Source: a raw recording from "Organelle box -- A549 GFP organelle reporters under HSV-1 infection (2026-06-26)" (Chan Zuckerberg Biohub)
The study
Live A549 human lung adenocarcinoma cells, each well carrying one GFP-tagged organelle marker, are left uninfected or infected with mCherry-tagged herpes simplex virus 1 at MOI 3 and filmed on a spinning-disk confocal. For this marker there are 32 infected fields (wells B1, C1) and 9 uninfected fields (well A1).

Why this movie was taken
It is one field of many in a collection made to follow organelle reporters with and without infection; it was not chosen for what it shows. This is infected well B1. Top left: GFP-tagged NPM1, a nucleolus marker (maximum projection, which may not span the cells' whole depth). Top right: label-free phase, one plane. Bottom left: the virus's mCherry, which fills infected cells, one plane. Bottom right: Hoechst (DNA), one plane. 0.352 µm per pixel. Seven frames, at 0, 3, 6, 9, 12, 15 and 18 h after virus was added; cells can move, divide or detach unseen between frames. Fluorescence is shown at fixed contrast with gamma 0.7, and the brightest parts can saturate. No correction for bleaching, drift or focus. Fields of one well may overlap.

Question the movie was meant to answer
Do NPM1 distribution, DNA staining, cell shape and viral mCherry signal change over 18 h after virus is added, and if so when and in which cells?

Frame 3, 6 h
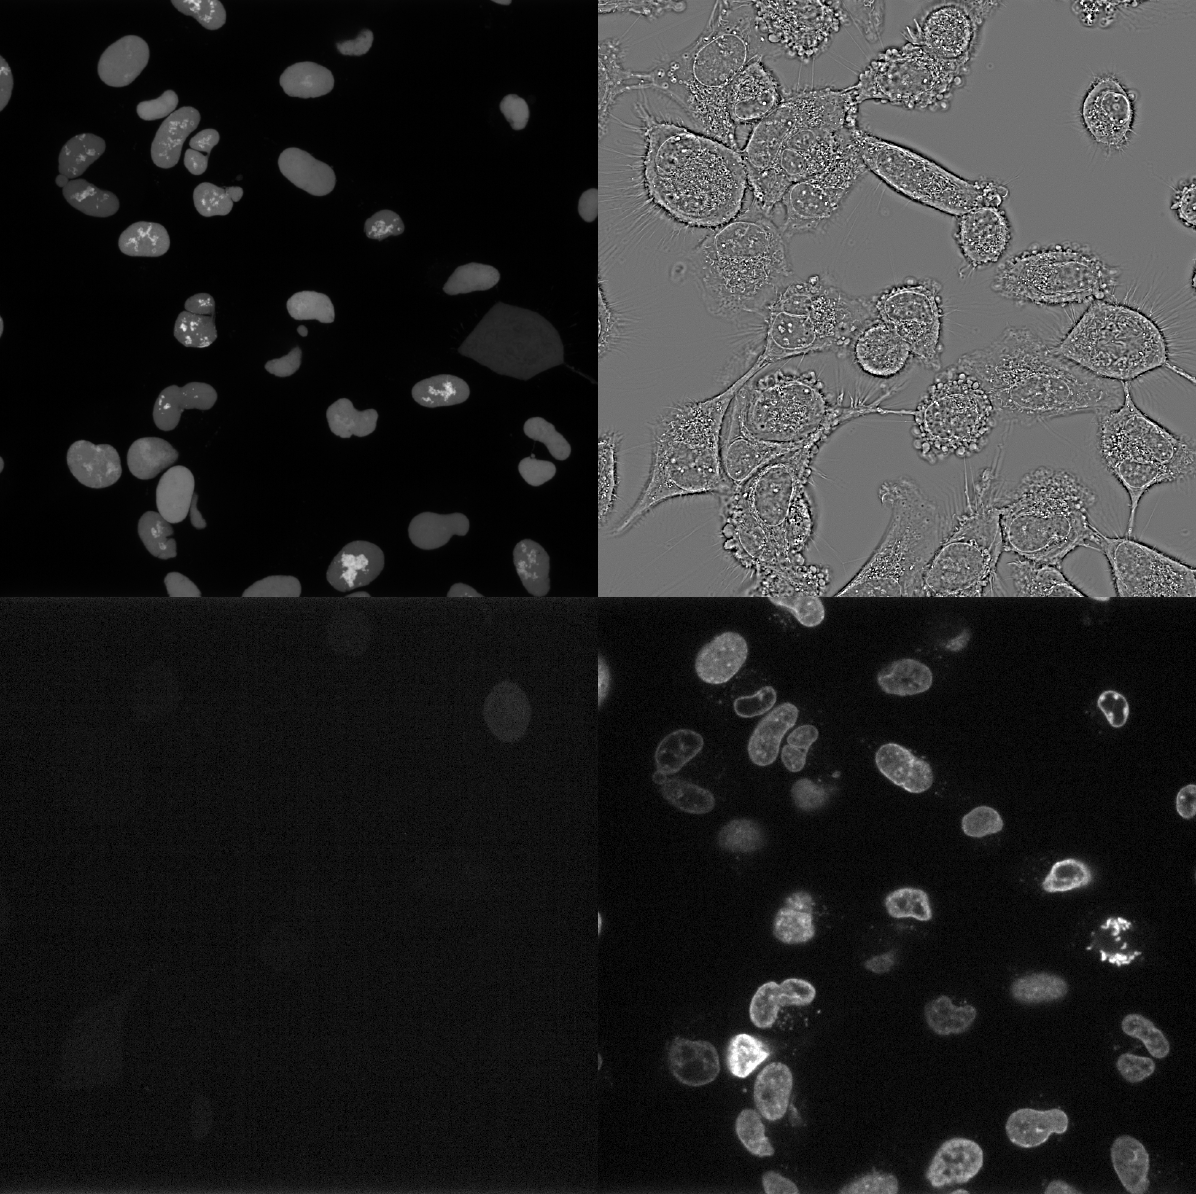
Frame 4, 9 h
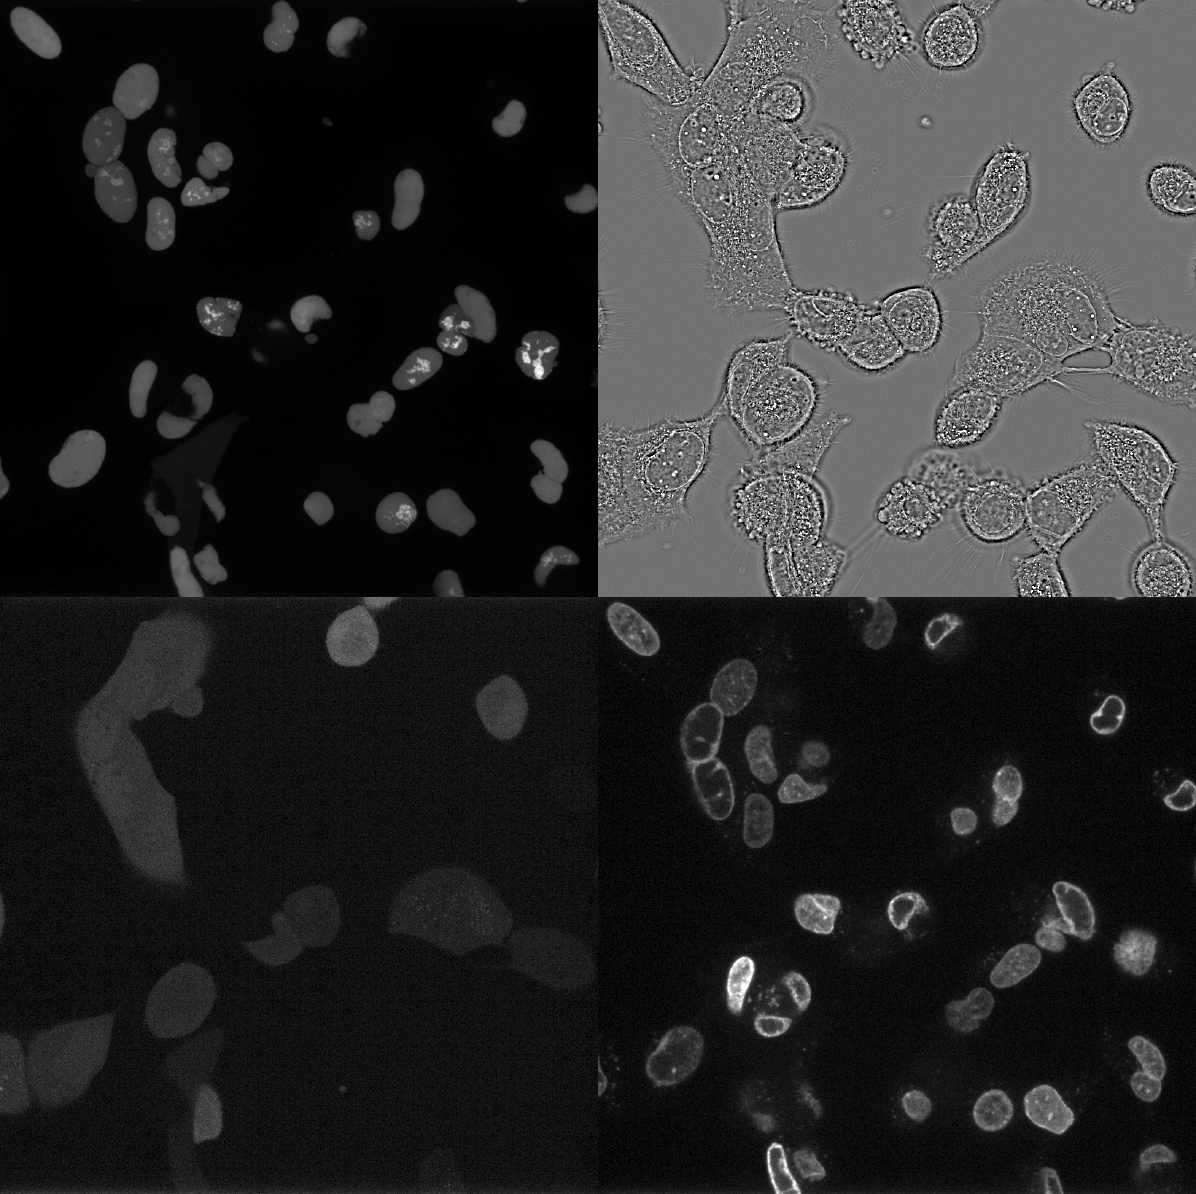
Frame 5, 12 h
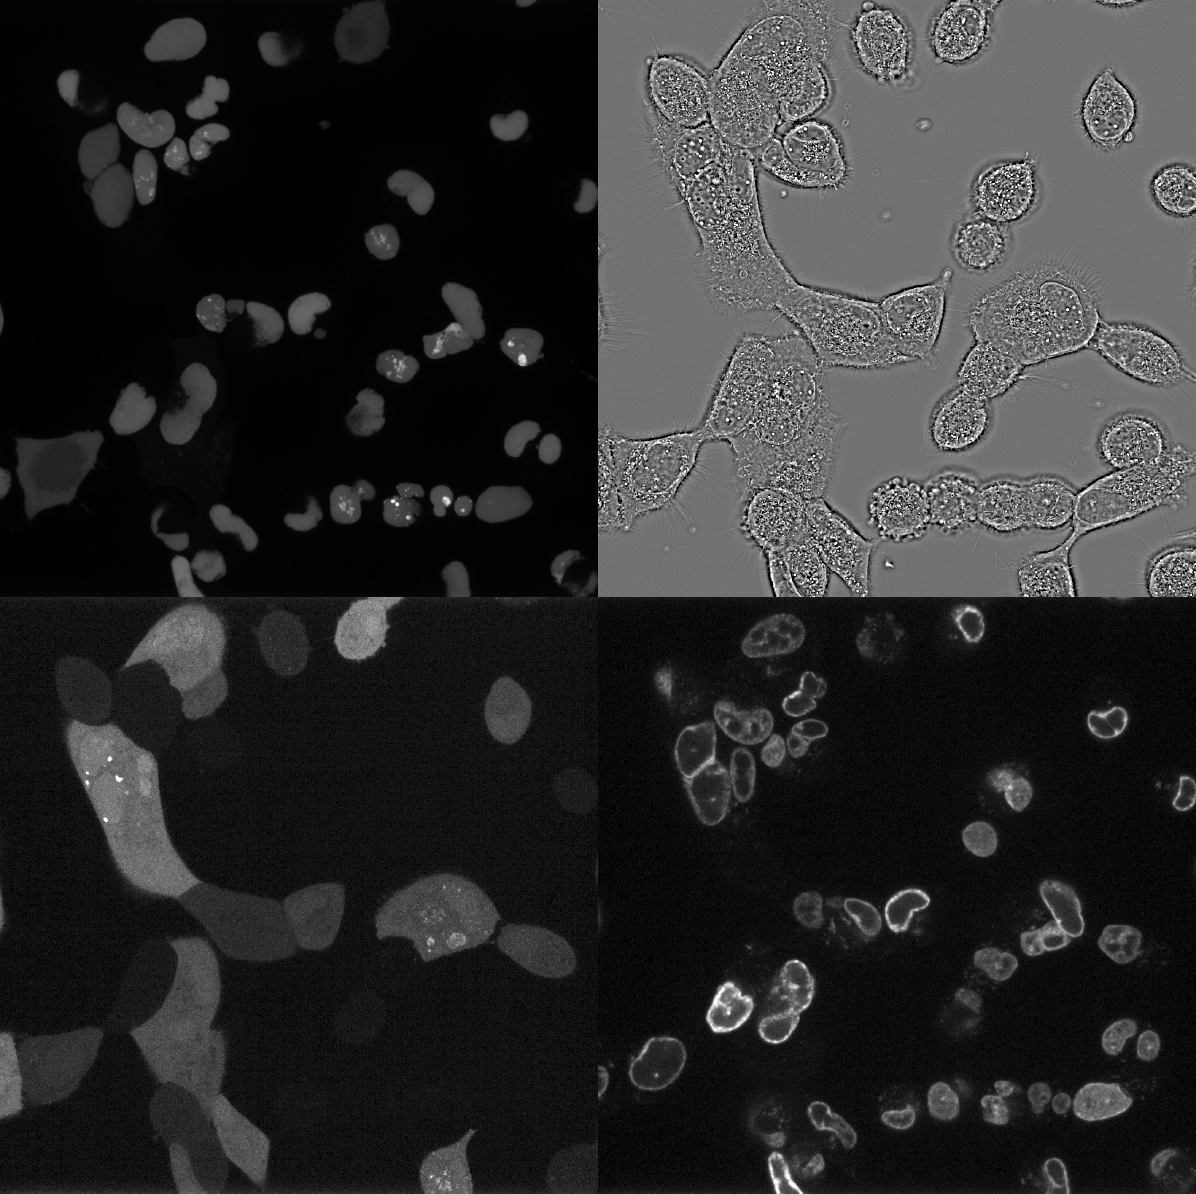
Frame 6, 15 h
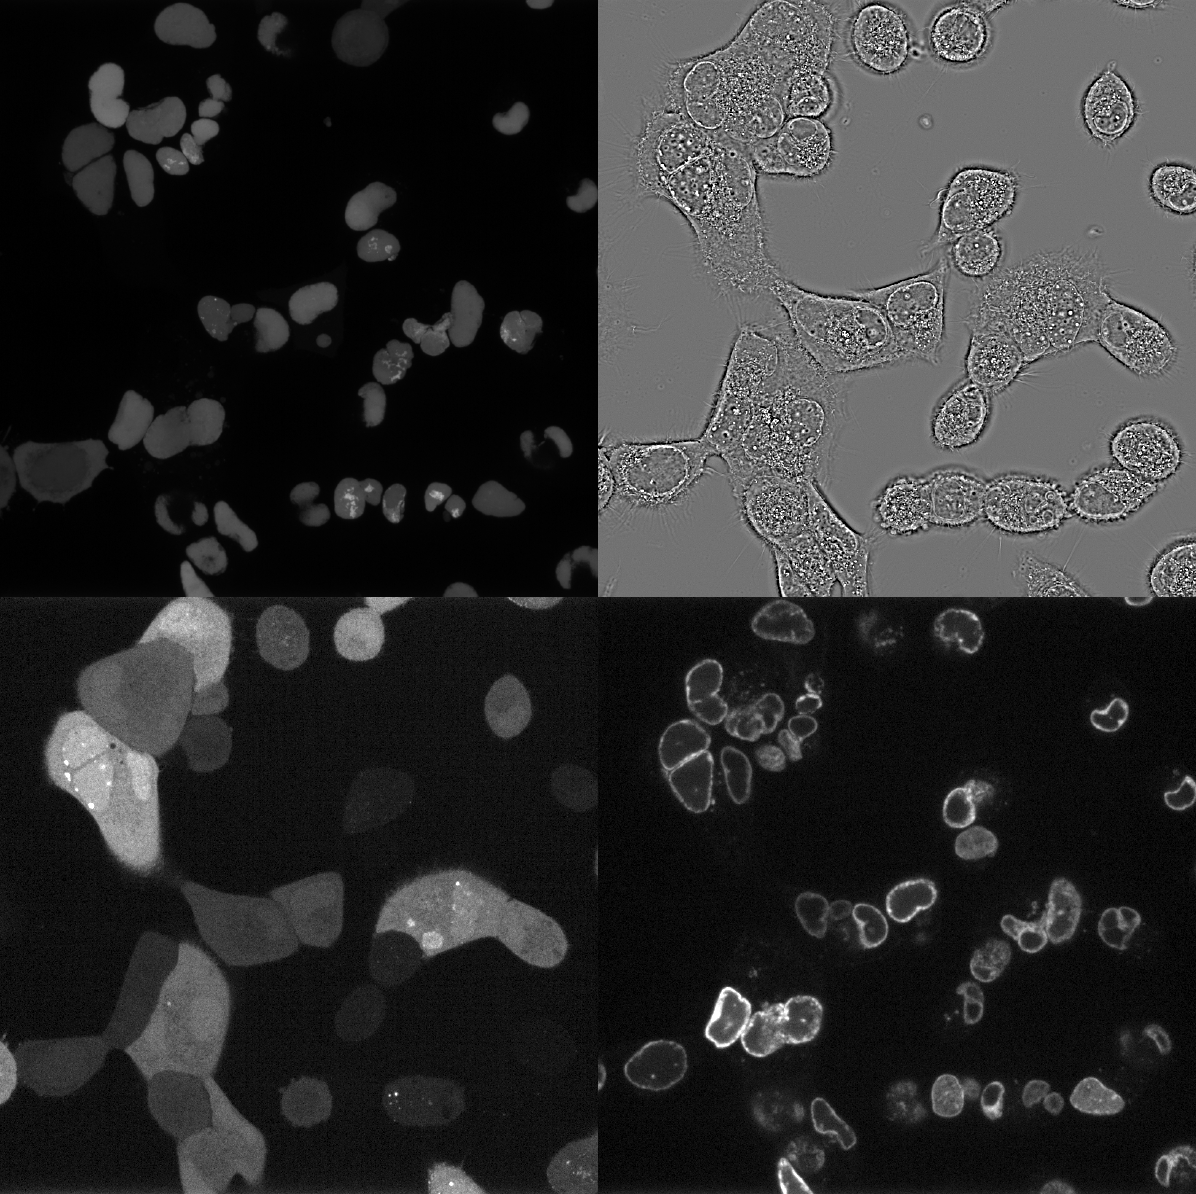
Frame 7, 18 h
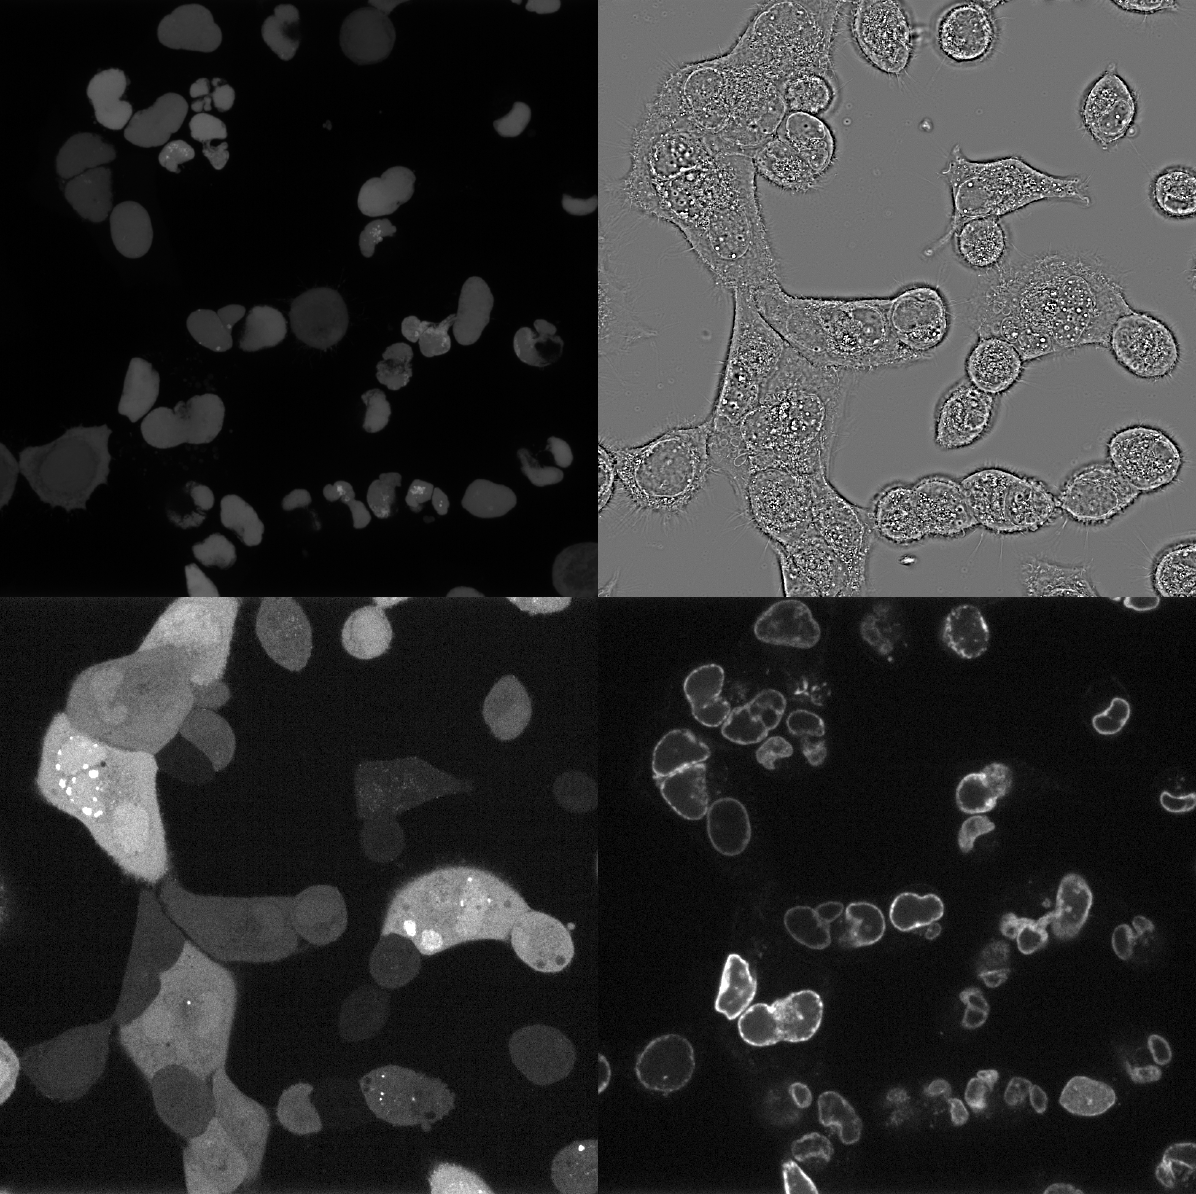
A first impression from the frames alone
Infected cells release NPM1 into the cytoplasm while a Hoechst-rimmed nucleus remains. Seen: NPM1 fills the angular cell out to its spiky edge at 12, 15 and 18 h, while a Hoechst rim persists and no condensed chromosomes are visible. A second cell goes from faint haze to almost even cell-wide NPM1 between 15 and 18 h. Known: HSV-1 disperses NPM1 from nucleoli into the nucleoplasm, and it affects nuclear pores and envelope. Inference: some infected cells take a second step, from loss of nucleolar retention to loss of nuclear retention. The redistribution lasts at least 6 h in the angular cell without the cell detaching, so it is not simply terminal lysis. Only a minority of strongly positive cells do it.

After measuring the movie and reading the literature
Late-infected cells spill nucleolar NPM1 into cytoplasm
Between 12 and 18 hours after herpes virus was added, about 17 of 132 counted nuclei in four infected fields had lost the nucleolar protein NPM1 into the whole cell while still visible as a DNA-outlined nucleus, and viral reporter brightness had almost stopped rising in most of these cells.

The tests that would settle mechanism (inert NLS reporter, export inhibitor, lamin, three-dimensional and minute-scale imaging) cannot be run on these data, and two automatic measures, a ring/nucleus ratio and cytoplasmic GFP area, do not separate infected from uninfected fields because dividing control cells score too. The finding rests on scoring chromatin by eye, unblinded.

HSV-1 is known to scatter NPM1 out of nucleoli. The reader proposed a second step, into the cytoplasm, and it is there. The angular cell has nuclear NPM1 at 9 h (219 against 0.8) and a cell-wide signal at 12 h (58 nucleus, 97 cytoplasm), kept to 18 h with its Hoechst rim and phase nucleus. The round cell loses its nuclear signal over 12-18 h (256, 187, 56), with a rim. A dividing cell at 6 h looks different, with condensed chromosomes.

At 18 h about 17 of 132 segmented nuclei in four infected fields from two wells show this (15 rimmed, 2 stippled). Two of nine uninfected fields, with 84 objects at 18 h, show no clear rim-bearing case; cytoplasmic NPM1 there is mitotic, newly divided, or without a clear Hoechst nucleus. One such control cell persists from 9 to 18 h and cannot be ruled out as a counter-example with one Hoechst plane.

Viral mCherry rose by a median x1.05 from 15 to 18 h in 16 tracked leaking nuclei, against x1.35 in 68 others; the difference survives stratifying by field (p=0.0006) and matching for brightness (15 of 16 below matched). It is not specific: 20 of 68 non-leakers also grew under x1.15, and two leakers grew x1.37 and x1.64. Four nuclei that leaked after 15 h had already grown slowly (x1.12-1.40 against x1.71), so loss of NPM1 is probably not what starts the slowing. Nuclei within a field are not independent.

In one apparently binucleate B1_1 cell both nuclei emptied in the same interval, which favours a cell-wide cause, from a single case. In 8 of 12 nuclei NPM1 is below its cytoplasmic level while mCherry is above in all 12, so simple equilibration is not enough. GFP is a maximum projection and mCherry one plane; projection cannot create the bright cytoplasm beside the nucleus, but it blurs such ratios.

Barrier damage seen by electron microscopy is a plausible basis. The record reports nothing, and I found no open paper showing it. Leak, failed import, export and a dying state stay open.

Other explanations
1. MITOSIS OR EARLY G1: explains the 6 h cell and most control cells; does not fit rim-bearing cells with uncondensed chromatin lasting up to 6 h. About 0.05.
2. LOCAL NUCLEAR ENVELOPE RUPTURE: possible in single-nucleus cells; no visible herniation; 6 h persistence and one paired emptying are against. About 0.2.
3. EXPORT OR CYTOPLASMIC BINDING OF NPM1: N/C below 0.9 in 8 of 12 is in favour; no inhibitor test. About 0.25.
4. EARLY CELL DEATH OR LATE-STAGE ARREST: slowed mCherry, already before NPM1 loss in 4 of 4 testable nuclei, and rounding in some, are in favour; attached cells, retained mCherry and no pyknosis are against completed lysis. About 0.35, overlapping with barrier failure.
5. PROJECTION OR DISPLAY ARTEFACT: GFP is a maximum projection, so cytoplasm above or below the nucleus can raise apparent nuclear GFP; it cannot make the cytoplasm beside the nucleus bright or fill a cell outline, and neighbours' cytoplasm stays dark. It cannot produce the main finding (under 0.03) but does limit N/C and total-signal claims.
6. NOT INFECTION-SPECIFIC: an uninfected A1_3 cell keeps cytoplasmic NPM1 with a dim centre from 9 to 18 h; Hoechst there is 12-20 against 11-13 around, so it may be anucleate or out of plane. With one Hoechst plane it cannot be excluded as a counter-example. About 0.15.

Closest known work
NEAREST OPENED: PMC3019417 (full): HSV-1, and UL24 alone, redistribute B23/NPM1; nucleolin is dispersed throughout the nucleus. Left as new here: a later cytoplasmic step in a minority of live cells, with a retained nuclear outline and slowed reporter growth.
PMC6584977 (passages): impaired pores and nuclear envelope in HSV-1 cells, partly Us3-dependent. Same: damage that could cause this. Differs: fixed cells, capsids and membranes, no host-protein leak in the passages read.
PMC10535440 (passages): UL24 drives B23 redistribution and has an export signal; no cytoplasmic NPM1 in the passages read.
PMC5378911 (passages): chromatin marginalised at the nuclear edge with channels; explains the Hoechst rim.
PMC8706699 (passages): egress review, favours envelopment/de-envelopment over impaired pores.
PMC11312075 (passages): NPM1 review, shuttling, names HSV-1 UL24/US11.
PMC7575006 (abstract only): circovirus moves NPM1 to nucleoplasm and cytoplasm; same direction, different virus.
PMC10317221 (abstract only): late translational shutoff in HSV-1 lacking VP22; a lead for the reporter plateau only.
PMC13710640 (abstract only): HSV-1 redistributes TDP-43 within the nucleus, no cytoplasmic TDP-43; a contrast.
PMC4101023 not in the open collection. The 2011 Virology paper on UL24 and B23 cited in a check was not opened and might show cytoplasmic B23.

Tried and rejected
AGAINST OR UNHELPFUL: (a) the automated ring/nucleus ratio does not separate conditions: it gave as many hits in control A1_3 (16 object-frames) as in infected B1_1 (9) or C1_0 (5), because of mitotic cells and neighbouring nuclei, and missed visible leakers; (b) area of cytoplasm-level GFP does not separate infected from control either, so the finding rests on scoring chromatin by eye; (c) 20 of 68 non-leakers also have mCherry growth under x1.15, and two of 16 leakers grew x1.37 and x1.64; (d) slowing precedes NPM1 loss in 4 of 4 testable nuclei, against loss as the trigger; (e) the persistent A1_3 control cell. The 9-nucleus mCherry test had a mispaired edge cell and is replaced. Summed projected GFP fell, but a maximum projection does not conserve signal, so no loss of protein is claimed. Cells with cytoplasmic GFP but no assignable nucleus (B1_6 at 9 h near x220 y480; B1_1 from 9 h near x560 y480) were not counted, so onset before 12 h is not excluded for them. Some hand-placed boxes missed the cell and were dropped.

